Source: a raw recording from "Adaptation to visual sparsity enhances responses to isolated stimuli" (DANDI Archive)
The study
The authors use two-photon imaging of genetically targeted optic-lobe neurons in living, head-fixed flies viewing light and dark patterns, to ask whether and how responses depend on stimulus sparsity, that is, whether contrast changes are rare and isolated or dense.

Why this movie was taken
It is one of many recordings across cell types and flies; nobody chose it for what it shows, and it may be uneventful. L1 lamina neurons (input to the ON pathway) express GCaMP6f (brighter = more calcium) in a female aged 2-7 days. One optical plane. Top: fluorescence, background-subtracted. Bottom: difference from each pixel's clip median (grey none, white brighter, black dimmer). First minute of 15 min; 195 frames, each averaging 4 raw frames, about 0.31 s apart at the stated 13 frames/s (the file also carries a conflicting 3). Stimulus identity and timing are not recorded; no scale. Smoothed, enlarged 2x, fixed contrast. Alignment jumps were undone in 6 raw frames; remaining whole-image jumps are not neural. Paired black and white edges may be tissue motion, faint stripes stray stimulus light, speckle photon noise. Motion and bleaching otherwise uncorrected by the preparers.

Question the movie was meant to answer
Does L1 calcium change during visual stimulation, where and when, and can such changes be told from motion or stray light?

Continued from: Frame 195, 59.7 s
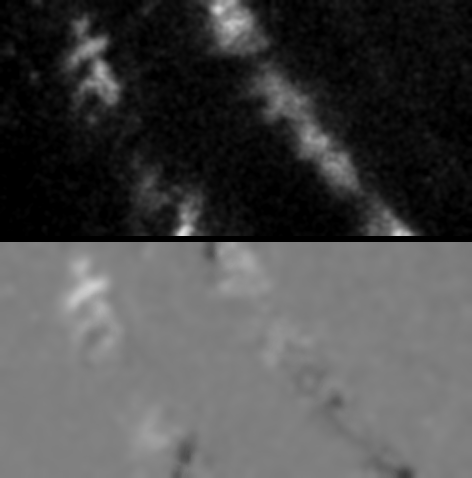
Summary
L1 neurons carry photoreceptor signals into the medulla, one per column. Other work shows that light-evoked histamine hyperpolarizes L1 and lowers terminal calcium, while darkening raises it (PMC4739767, PMC6845231), which would explain the changes here. Displacement dominates the first 0.6 s; the terminals then sit in a raised state until 4.0 s. From 4.3 to 17.5 s they alternate between low and raised calcium about every 2.05 s, with rises near 5.2, 7.4, 9.5, 11.4, 13.5, 15.4 and 17.5 s. The patchy row roughly doubles in brightness from low to high. The seventh episode lasts about 4 s and ends by 21.5 s. The row then recovers slowly and stays near its median, apart from brief responses at 27.1, 40.0 to 40.3, 46.5 to 47.1 and 56.6 to 57.2 s, the last three travelling along the row. It rises together again at 58.2 s and sags by 59.7 s. Sideways displacement recurs throughout.

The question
Largely yes. L1 calcium changes, most clearly in the patchy row, its loop and the two uppermost band segments. Compare 7.4 s, when these arbors are bright in place, with 14.8 s, when they are dim. Three things separate this from artefact. Sideways motion shows as paired edges (0.3 and 29.2 s) and does not track the row during the cycles. The background is about 30% grainier when terminals are dim, so stray light cannot create the gains and instead suggests when light was on. Two other L1 flies show the same alternation of background grain over the first 22 s, and terminal calcium that alternates in step. One of them also repeats the later brief responses within about a frame. A focal shift would not recur on the same clock in different brains. The stimulus itself is still inferred, and nothing here measures sparsity directly.

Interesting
1. The row changes proportionally more than the band: about 2.1-fold between low and high phases, against 1.3 to 1.4-fold in the two uppermost band segments. The absolute gains are similar, so the band's higher baseline may account for most of the difference. The middle and lower band segments hardly change, which baseline alone does not explain. Confidence is moderate. Imaging both layers with a calcium-insensitive red marker during full-field flashes would test it.

2. The brief later responses run along the row, loop first near 40 and 47 s but last near 57 s. Retinotopic columns answering a dark feature that moves one way and then the other would do this. Confidence is moderate to high for the order, lower for the stimulus. Aligning a stimulus log with mapped receptive fields would decide.

3. Raised calcium sags during long bright phases (54 to 26% above median from 17.5 to 21.2 s, and again after 58.2 s). A transient contrast response above a sustained luminance component, known for L1 (PMC8967382), would fit. Confidence is moderate. Dark steps of varied length, with voltage imaging of L1 and calcium imaging of photoreceptors, could locate the adaptation.

4. Faint patches far beyond the band brighten briefly at both dark and light switches and during the moving responses, in two flies. They may be other labelled neurites with a different response, or stimulus light. Confidence in the timing is moderate, in the source low. Imaging that region with the laser off, then on, would separate them.

